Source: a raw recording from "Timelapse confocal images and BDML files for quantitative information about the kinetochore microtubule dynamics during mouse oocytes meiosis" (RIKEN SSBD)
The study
The authors ask how Aurora B/C kinase and PP2A-B56 phosphatase regulate the attachment of kinetochores to microtubules during meiosis I, using live confocal imaging of mouse oocytes.

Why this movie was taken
It is one of a series following kinetochores and chromosomes in an experiment with the Aurora B/C inhibitor AZD1152. The archive labels every oocyte of the series as treated, but controls may be included, so this oocyte's treatment is unconfirmed; dose and time of addition are unknown. Green is mEGFP-CENP-C (kinetochores), red is H2B-mCherry (chromosomes); microtubules are not labelled. Single panel, maximum projection of 17 planes 1 µm apart, covering a 30 µm field around the chromosomes, not the whole oocyte; 0.059 µm per pixel. There are 91 time points at an unknown interval, from three joined segments. File order was reversed so that the movie should play forwards, but the time direction is less certain for this oocyte, and the earliest part seems to be missing. The field was probably re-centred during imaging, so sudden whole-field shifts are probably not chromosome movement, and chromosomes can leave the imaged volume. Depth is lost in projection, bleaching is uncorrected, and faint speckle is noise.

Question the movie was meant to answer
How do the kinetochores and chromosomes move and arrange themselves over time during meiosis I in this oocyte?

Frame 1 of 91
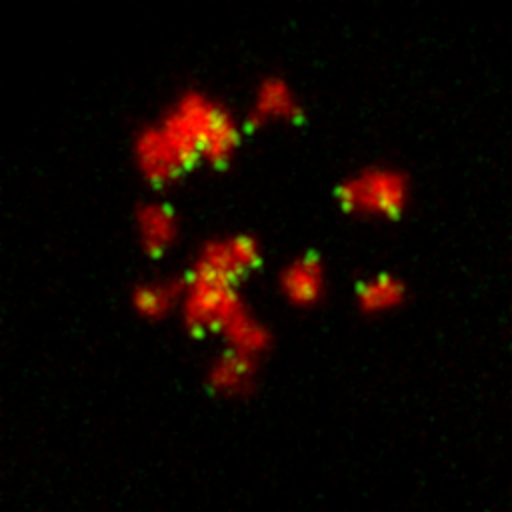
Homologous chromosomes in this mouse oocyte are still paired as condensed bivalents and sit scattered around a chromosome-poor centre, most consistent with prometaphase I. H2B-mCherry marks their chromatin. mEGFP-CENP-C marks the inner kinetochores, where microtubule-binding proteins assemble. A mouse oocyte normally has 20 bivalents. In each, the two sister kinetochores of one homologue act together and should attach to one spindle pole, while the partner homologue's pair attaches to the other. The spindle assembles without centrioles and early attachments are often wrong; in other work, Aurora B/C destabilises these by phosphorylating kinetochores, and PP2A-B56 opposes it, letting attachments stabilise. The experiment asks what happens to this balance when Aurora B/C is inhibited, though this oocyte may be a control.

No metaphase plate exists here: several bivalents lie alone and the rest overlap in two large groups. In the upper group, kinetochores line the side facing the centre while the arms point outward, and a neighbouring bivalent tapers toward two separated kinetochores. Probably an unlabelled early spindle fills the centre, holding kinetochores along its surface and pushing arms out, as in the prometaphase belt known from mouse oocytes. A smaller bivalent nearby has CENP-C at opposite ends, compatible with bi-orientation, but one projected frame cannot prove attachment or tension.

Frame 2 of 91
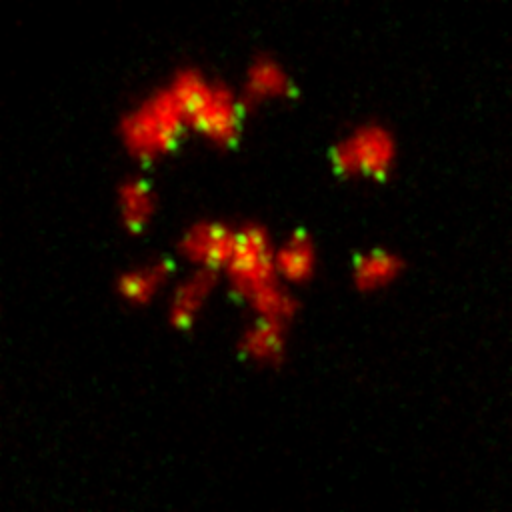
The bivalents stay in prometaphase, and the main change is a rearrangement within the lower group. Every chromosome shifted the same way, which is probably drift or re-centring. Relative to that shift, the outermost lower bivalent and the chromatin leading to it swung about 3 µm sideways, and the crowded group opened into separate strands. One strand is now a long, thin bivalent with CENP-C at its outer end and probably at its inner end too, in the crowded region. The bivalent beside it narrows into a chromatin thread ending in a kinetochore that earlier seemed to belong to the large group. Such tapering suggests pulling through the kinetochores, although rotation in depth could also reveal it.

Probably these kinetochores are sliding along or exchanging early microtubule contacts while the spindle reorganises. The upper group and isolated bivalents largely keep their places and kinetochore positions around the chromosome-poor centre, so this is local rearrangement, without plate formation. It does not reveal whether Aurora B/C is inhibited.

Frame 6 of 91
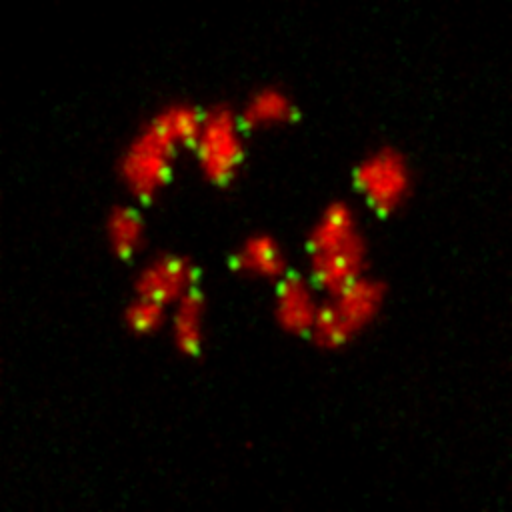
The lower group now breaks apart, and the bivalents spread into a more open ring around the chromosome-poor centre, which strengthens the prometaphase-belt reading. The crowded core divided in stages: a few bivalents stayed on one side, a larger set moved roughly 3 µm away and merged in projection with a formerly isolated bivalent, and one was left in the gap between. The main separation came between two consecutive time points, while the isolated bivalents across the centre changed position much less relative to one another, so drift alone cannot explain it.

Probably kinetochores are sliding along the surface of a growing, unlabelled spindle that pushes chromosomes outward; spindle rotation in depth could contribute. The bivalent in the gap carries CENP-C beyond its chromatin on one side and a second signal near the other, suggesting pulling, perhaps from opposite directions. The upper group also begins to split into two lobes. No plate has formed, and Aurora B/C status remains unresolved.

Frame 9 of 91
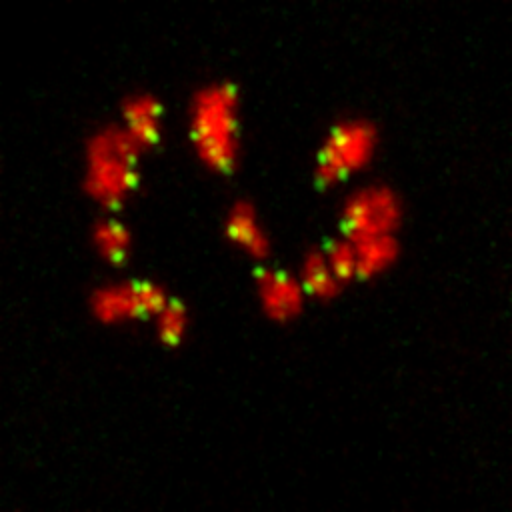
The bivalents keep sorting along the prometaphase ring, as neighbours part and others come together around the chromosome-poor centre. The upper group finishes splitting: one lobe stays with the arc, while the other is joined by the formerly separate small bivalent to form one elongated mass in projection. Across the ring, a thin bivalent appears to leave the larger set for the neighbouring chromatin, passing through a stretched stage with a kinetochore at its inner tip before looking compact again. Individual bivalents also become distinguishable in the rest of that set. Many kinetochores still face inward, which supports sliding along an unlabelled spindle surface.

The bivalent inside the ring behaves differently. Its two main CENP-C signals fall from about 2 to under 1 µm apart in projection, and the leading kinetochore no longer protrudes. This weakens the suggestion of opposed pulling: its attachments may have changed, or it tilted in depth. No plate has formed, and Aurora B/C status remains unresolved.

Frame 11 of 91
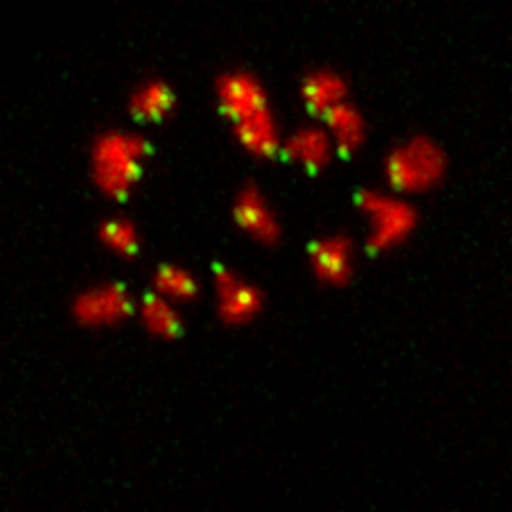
The bivalents keep separating along the prometaphase ring, and their shape becomes readable: homologues held together by crossovers, with centromere ends reaching toward the spindle region. The lower-left cluster resolves first, into one bivalent with both kinetochores at its inner end and two smaller ones with CENP-C near opposite ends. Then the upper-right mass opens into three bivalents, each with two main CENP-C signals. Beside them one bivalent forms a V, with kinetochores about 3 µm apart at its inward tips. Mouse centromeres lie near chromosome ends, so its apex probably holds the chiasma.

The lower bivalent moves away from the one inside the ring, and its kinetochore spacing grows from about 1.3 to 2.4 µm as one end tapers, suggesting pulling, though tilting could contribute. The inner bivalent's signals stay close together, so behaviour is not synchronised. Two small lower-right bivalents now overlap. Kinetochores are probably still sliding along the spindle surface; no plate has formed.

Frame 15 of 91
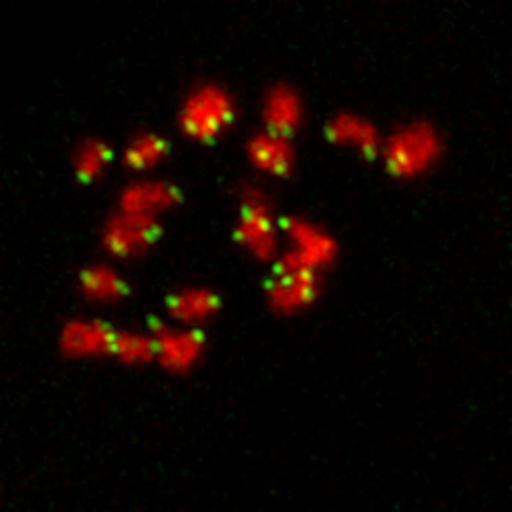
The bivalents are changing partners along the prometaphase ring and turning their homologous kinetochores apart, but have not congressed to a plate. The upper-left chromatin separates into two small bivalents, each with CENP-C near opposite ends. On the lower side, a small bivalent turns and its kinetochore spacing grows from about 1.6 to 2.4 µm. Most of the gain comes at the first time point, and the spacing then nearly holds. This fits tension across a bi-oriented pair, although tilting into the image plane could lengthen it too.

On the opposite side, bivalents move inward. One leaves the upper group, briefly overlaps a neighbour, then appears to join the inner bivalent. The V-shaped bivalent and its isolated neighbour part by about 5 µm, advancing at every time point, and the V joins the lower-right pair with its leading kinetochore still ahead of its arms. Such steady, kinetochore-first travel fits gliding along microtubules, with spindle rotation possibly contributing. The inner bivalent now seems to border a smaller ring rather than sit inside it. Aurora B/C status remains unresolved.

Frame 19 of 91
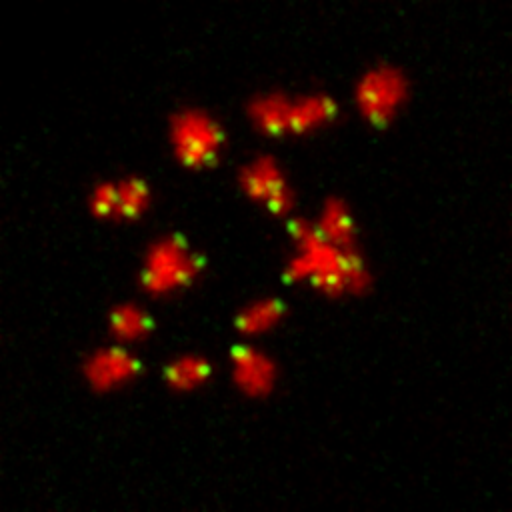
The bivalents keep redistributing along the prometaphase belt, and more can now be followed singly, but they are not congressing to a plate. The lower chain separates into individual bivalents, while the inner chromatin parts: one bivalent apparently joins an upper neighbour, with its leading kinetochore briefly at the tip of drawn-out chromatin, and the rest merges into the lower-right mass. This fits kinetochore-led transport. On the opposite side, two small bivalents draw together, and another pair packs side by side, with four CENP-C signals around its edge.

Orientation still differs between neighbours. Several small bivalents keep kinetochores at opposite ends, roughly 2 µm apart, consistent with bi-orientation. In the larger lower-right member of the former chain, the signals converge from about 2.7 µm to nearly one spot at its inward end. Both homologues may now face one pole, or the bivalent may have rotated in depth. Attachments are probably still being exchanged; this variation does not establish Aurora B/C status.

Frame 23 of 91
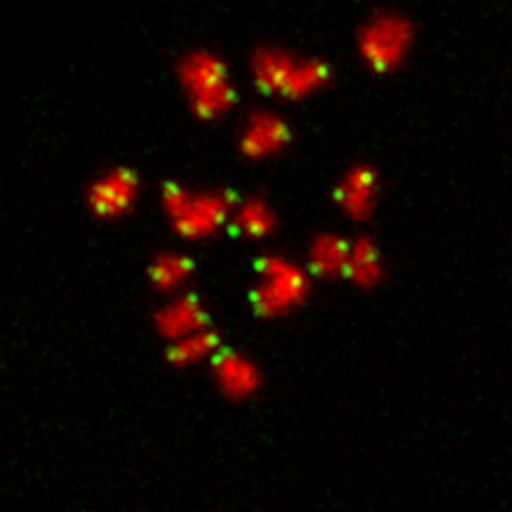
The bivalents redistribute around a smaller prometaphase ring instead of congressing to a plate. The lower-right mass opens in stages: three bivalents separate along its outer side, two of them ending up adjacent, while the rest moves the other way and merges with the small lower bivalent. The lower chain also closes up. One member moves from about 5 to 2 µm from its neighbour and lies beside it, keeping kinetochores at opposite ends, consistent with bi-orientation. Kinetochores from both sides now border the same chromosome-poor space, supporting transport around an unlabelled spindle surface, with rotation possibly contributing.

One inner bivalent's leading kinetochore disappears from the upper group, and a small bivalent appears beside the central-left mass, faint at first. They may be the same bivalent, but it could also have risen into the imaged volume. The larger lower bivalent still carries both signals at its inward end, now just resolvable, so co-orientation or tilt both remain possible. Aurora B/C status remains unresolved.

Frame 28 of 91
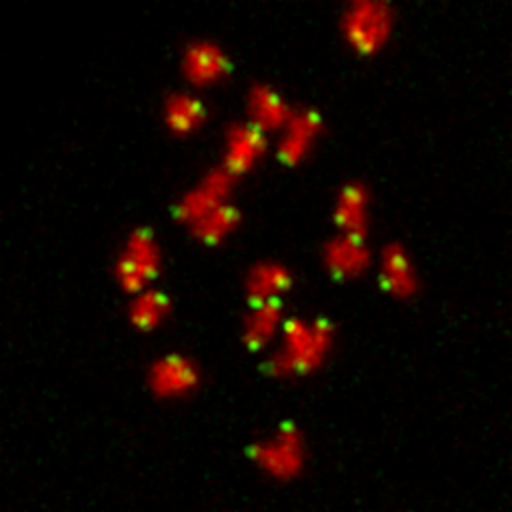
The kinetochore pairs turn toward one common direction, so a spindle axis is probably emerging within the prometaphase belt. Earlier their directions were mixed; most now lie roughly parallel, most clearly just before the end of the interval, as expected when a bipolar spindle forms.

The belt still exchanges bivalents. The slender member of the lower chain goes from about 2 to 6 µm from its larger neighbour over successive time points, reaching the lower-right group with CENP-C still at opposite ends, roughly 2.5 µm apart. Neighbours left behind rule out drift alone; kinetochores probably glide along the unlabelled spindle, perhaps as it rotates.

The outermost lower bivalent opens into a V: its inward kinetochores part from about 0.8 to 2.6 µm, mostly by the middle of the interval, then hold. Its homologues are probably now pulled in diverging directions from a shared chiasma, so lasting co-orientation looks less likely, though tilting could contribute.

Late on, the upper-left mass separates into two bivalents with two CENP-C signals each. No plate has formed, and Aurora B/C status remains unresolved.

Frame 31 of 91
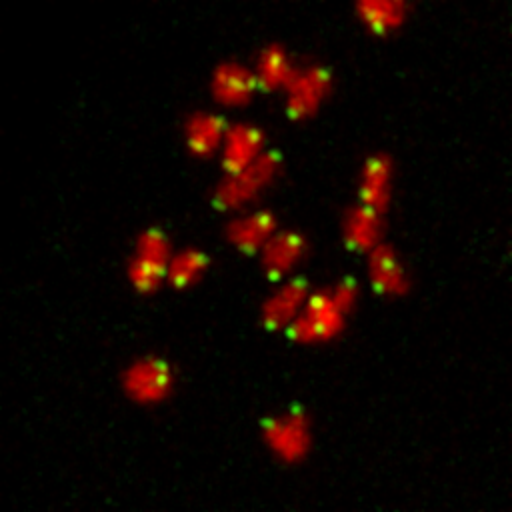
Most bivalents keep the orientation they came to share in the last interval, which supports an established bipolar spindle axis even though no finished plate exists. In the central and right-hand bivalents, the two CENP-C signals line up roughly parallel while the bivalents themselves keep moving. The central-left mass opens to reveal an elongated bivalent whose second kinetochore emerges late from behind a neighbour; its ends are about 4.3 µm apart along the same direction, consistent with bi-orientation under tension.

The bivalent it leaves approaches the inner bivalent from about 4.7 to 2.1 µm, and they settle side by side. With their neighbours they form a diagonal row across the shared axis, perhaps early congression. A small bivalent on the left also swings inward around its larger neighbour.

The outlying bivalents lag, with both kinetochores still facing inward. The lowest one's gap narrows to about 1.9 µm, weakening my earlier case against lasting co-orientation. Aurora B/C status remains unresolved.

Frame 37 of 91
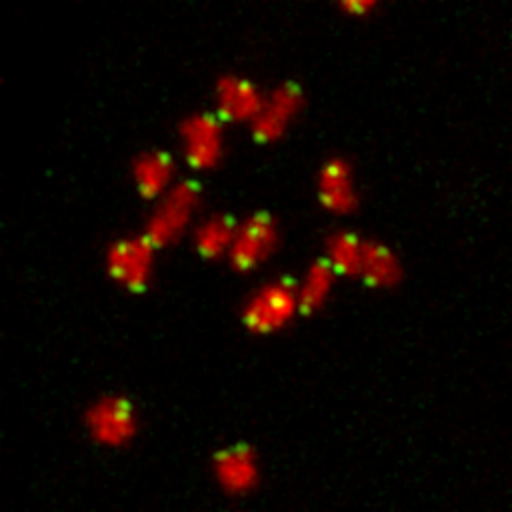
The central bivalents are gathering into a looser equatorial band, while the outliers fall behind, so congression is now probably under way. The elongated bivalent moves from about 7 to 4 µm from the left cluster, with its kinetochores still more than 4 µm apart. A small bivalent leaves that cluster and apparently joins the central pair, whose members slide past each other and then probably overlap. A slender bivalent separates from the lower-right mass, its kinetochores about 3 µm apart, and two right-hand bivalents turn from a chain to side by side. Staying bi-oriented while changing neighbours suggests they are gliding along a spindle whose axis is already set.

The two lower outliers end about 2.5 µm farther from the main set, with both kinetochores still facing it. They, and the one at the top, may be held near opposite poles by wrongly oriented attachments, possibly separating as the spindle elongates. Aurora B/C status remains unresolved.

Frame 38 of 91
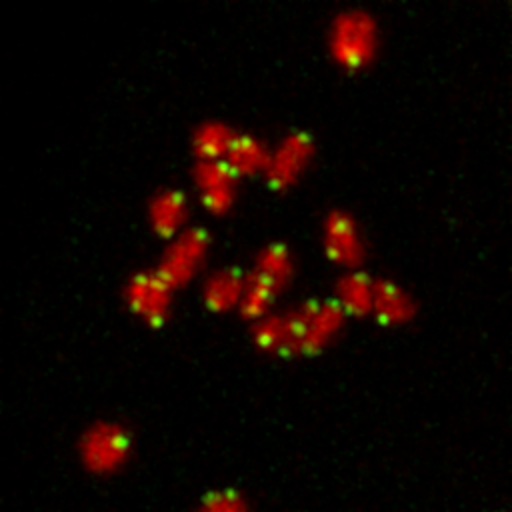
The central bivalents keep sorting into a bi-oriented band, now in near side-by-side register. After allowing for a shared shift of nearly 3 µm, probably re-centring, the two overlapping central bivalents slide partly past each other and show four CENP-C signals along the common axis, confirming the overlap suspected earlier. In the lower-right mass, two crowded bivalents spread toward the slender one, making a row of probably three with about six signals. Gliding along the spindle while keeping bi-orientation fits this.

One of the upper-left bivalents, followed until just before and then briefly merged with a neighbour in projection, can be resolved again. The count is close to the expected 20, so no bivalent needs to have joined or left the group.

The top bivalent, now fully visible, has its CENP-C at its inward end. Its position opposite the lower outliers, roughly along the shared axis, strengthens the case for chromosomes held near two poles. They show no clear approach to the band. Aurora B/C status remains unresolved.

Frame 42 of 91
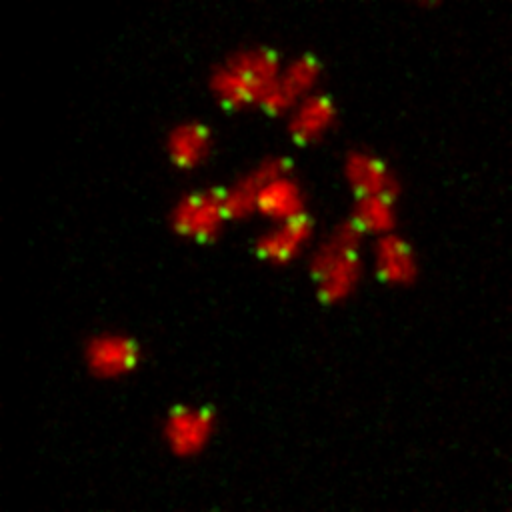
The spindle is probably turning as one unit while the bivalents keep sorting within its band. Many kinetochore pairs rotate clockwise, and the line joining the top outlier to the left-hand lower outlier turns by about 10°. This shared turn strengthens the view that the outliers lie near opposite poles of one spindle.

One bivalent, probably from the central pair, crosses the gap early and settles beside the slender upper bivalent, still bi-oriented-looking. A lower-right row member apparently joins the central mass. There, late on, one bivalent moves against the elongated bivalent and looks compact and bright with one CENP-C signal, probably tilted end-on. The elongated one stays stretched, about 4.5 µm between kinetochores.

The outliers do not approach the band. Both lower ones keep two CENP-C signals at the end facing it, consistent with both homologues attached to one pole or failing to bi-orient, though the pair draws from about 8 to 6 µm apart. Congression remains incomplete; Aurora B/C status is unresolved.

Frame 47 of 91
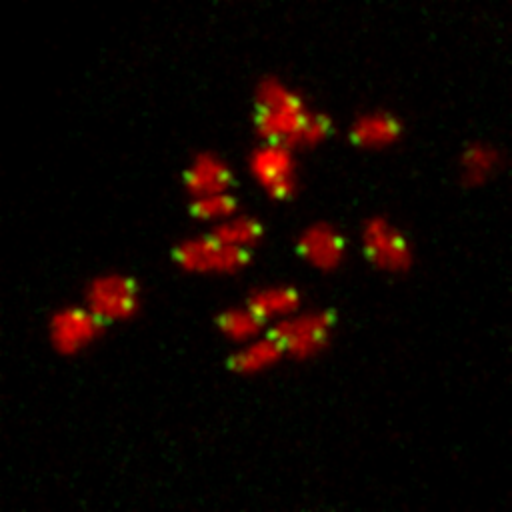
The spindle probably turns further as a unit, while its outer bivalents stay polar. Most kinetochore pairs rotate clockwise by roughly 30–40°, and the line joining the top outlier to the left-hand lower outlier turns by nearly 30°, too coordinated for independent motion. All three outliers still point both CENP-C signals toward the band, now also clear in the top one before it fades, probably leaving the imaged volume. The lower two close from about 6 to 3 µm apart, mostly in one step, as if gathering at one pole.

Within the band, the left mass opens into a ladder of four parallel, bi-oriented-looking bivalents, the longest about 4 µm between kinetochores, probably the elongated one. The compact bright bivalent separates and moves to the upper group; its two signals, about 1.4 µm apart, lie across the shared axis, so it is tilted or not yet bi-oriented. Congression remains incomplete; Aurora B/C status is unresolved.

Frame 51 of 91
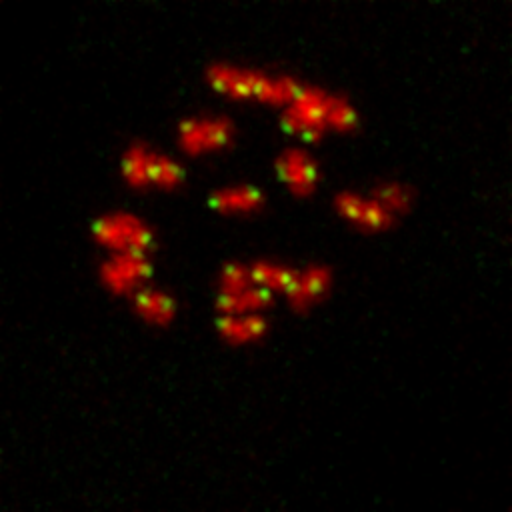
The spindle is probably tilting in depth as it keeps turning, so the equatorial band is seen more face-on and opens into a ring with two bivalents inside it. Most kinetochore pairs rotate clockwise again, and many shorten in projection: the longest goes from about 4 to 3 µm, mostly in the last step, and the lowest from about 3 to 2 µm. One lower outlier fades out, while the top outlier dims, then returns beside the right-hand bivalent. General loss of tension could also shorten pairs, but would not explain these depth changes.

The bivalents also rearrange individually. The longest moves toward the remaining lower outlier until they touch in projection, and a smaller one leaves the lower-right group to join them. That outlier keeps both CENP-C signals facing inward, so its apparent entry into the ring is not evidence of bi-orientation. The compact bright bivalent joins the upper chain, with its signals probably still both at its inward end. Congression remains incomplete; Aurora B/C status is unresolved.

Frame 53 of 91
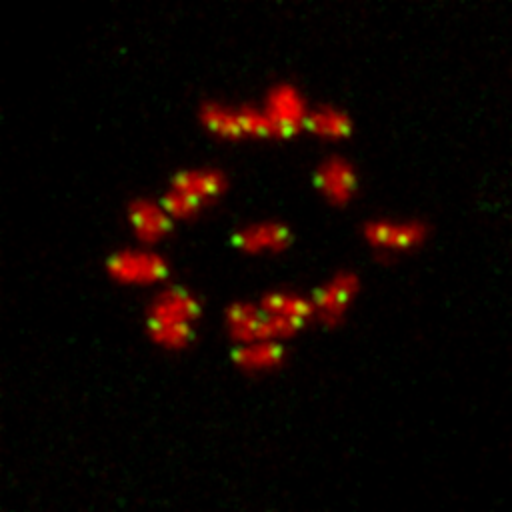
The equatorial ring holds together while single bivalents slide around it, and the coordinated turning has nearly paused. The central and longest bivalents keep almost the same orientation. The longest stays near 3 µm between kinetochores and the central and lowest pairs lengthen slightly, so the earlier shortening does not continue, which favours tilt over general loss of tension. One of the two inner bivalents moves outward, from about 4 to 5.5 µm from the other, mostly in the last step. On the left, two overlapping bivalents stack side by side, then part, and one joins the neighbour above, still bi-oriented-looking.

The longest bivalent pulls clear of the lower outlier, so their contact was temporary. That outlier still points both CENP-C signals inward, and the smaller bivalent packs against it. What is probably the compact bright bivalent now projects outward, its CENP-C merged at the inward end, consistent with co-orientation or tilt. Congression remains incomplete; Aurora B/C status is unresolved.

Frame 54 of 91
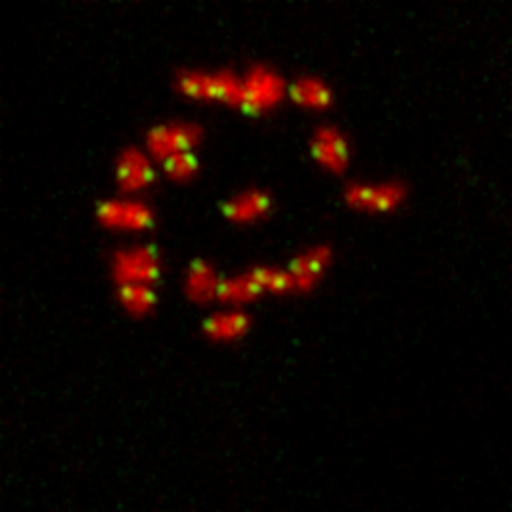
The equatorial ring survives while its bivalents spread along it, and its spindle is probably tilting further. After allowing for a shared shift of about 2 µm, probably re-centring, several left-hand and lower bivalents sit about 1 µm farther clockwise around the ring, with little turning of their kinetochore axes. This suggests sliding around the spindle more than whole-spindle rotation. Many CENP-C pairs shorten by roughly 10–25%, the lowest from about 2.4 to 1.8 µm, so last interval's small lengthening did not last. Further tilt would explain this, but one step cannot exclude reduced tension.

The lower mass opens into a chain. Its left member swings outward from its neighbour and shows one clear CENP-C signal at its inward end; its partner is probably hidden or dim, so its orientation is uncertain. The lower outlier and its smaller neighbour now separate visibly: only the smaller looks bi-oriented. The compact bright bivalent draws closer to the ring, its kinetochores still inward. Aurora B/C status remains unresolved.

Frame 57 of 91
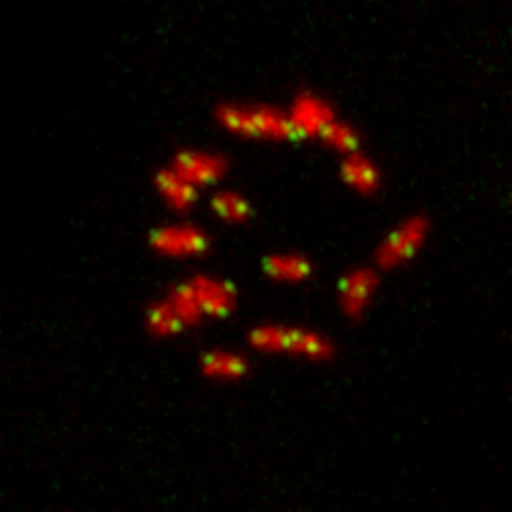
The bivalents keep sliding along the equatorial ring in different directions, while the spindle probably turns slightly as a unit. After allowing for a shared shift of nearly 3 µm, probably re-centring, the right end of the lower chain breaks away and moves up the ring toward the right-hand bivalent, while the chain's left member goes the other way and merges with the lower outlier. Opposite movements rule out rigid rotation alone. A small upper-left bivalent also slips inward, from about 1.5 to 3 µm from its neighbour, keeping its kinetochores at opposite ends.

Many CENP-C pairs turn clockwise by 10–20°, yet the central, longest and lowest pairs keep nearly the same spacing (about 2.1, 2.7 and 1.8 µm). The earlier shortening has thus paused, which argues against progressive loss of tension. The outlier's pairing is now ambiguous within its mass, but the compact bright bivalent still points its kinetochores inward. A faint bivalent appears briefly outside the ring, perhaps a polar outlier at the edge of the imaged volume. Aurora B/C status remains unresolved.

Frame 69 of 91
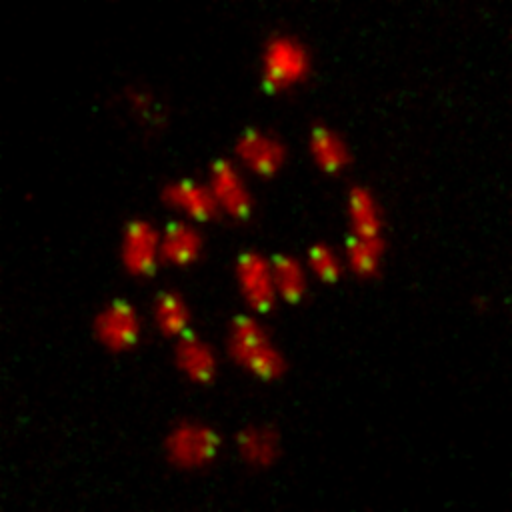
The spindle probably turns as a unit while tilting back toward the image plane, so polar bivalents separate from the equatorial ones. Most kinetochore pairs rotate clockwise by roughly 50° and lengthen slightly: the longest goes from about 2.7 to 3.0 µm and the lowest from 1.8 to 2.6 µm. This strengthens tilt as the cause of the earlier shortening. The three inner bivalents line up side by side across the shared axis, but the belt is still open rather than a tight plate.

Polar bivalents emerge on both sides. The lower outlier passes beneath the chain and comes out beyond it, joined by a dim bivalent, perhaps the one lost earlier; their CENP-C signals face each other, suggesting a pole between them. Another faint bivalent appears toward the opposite pole, perhaps the top outlier. These were probably polar throughout and only projected onto the ring.

The compact bright bivalent differs. It lay level with the band when the spindle was seen side-on, yet ends about 4 µm poleward of its nearest neighbours, its inward kinetochores parting and then closing to about 0.9 µm. It probably moved poleward itself, with tilt exaggerating the distance. Aurora B/C status remains unresolved.

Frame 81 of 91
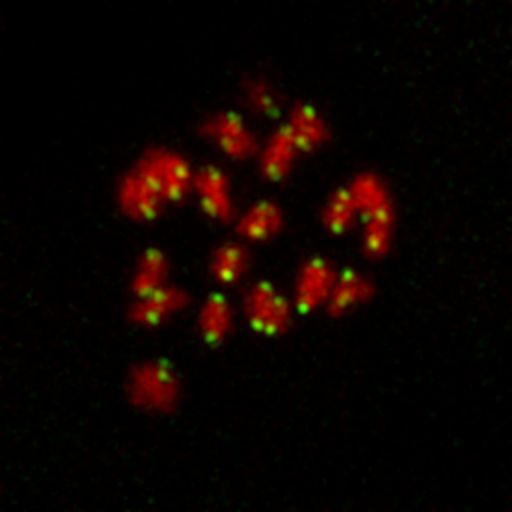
Two bivalents return from near the poles and probably congress into the equatorial band. The compact bright one, which left the band's level only in the last interval, approaches over several time points and settles beside the right-hand bivalents. One of the paired lower outliers, polar for much longer, then moves about 7 µm to the band's left side within about three time points, while its partner stays behind. Independent movement on both sides argues against tilt alone, and suggests kinetochores have exchanged polar attachments or are being carried along microtubules. The left-hand mass now shows four CENP-C signals, compatible with two bi-oriented bivalents, but the bright bivalent's orientation is obscured by overlap.

One outlier remains toward each pole, the upper one having come into view after being faint. Both keep their kinetochores facing the band. Most kinetochore axes turn clockwise, and the band narrows before reopening. At the end both outliers draw closer together with the upper one dimming, and many pairs shorten, best explained by renewed spindle tilt. Congression remains incomplete; Aurora B/C status is unresolved.

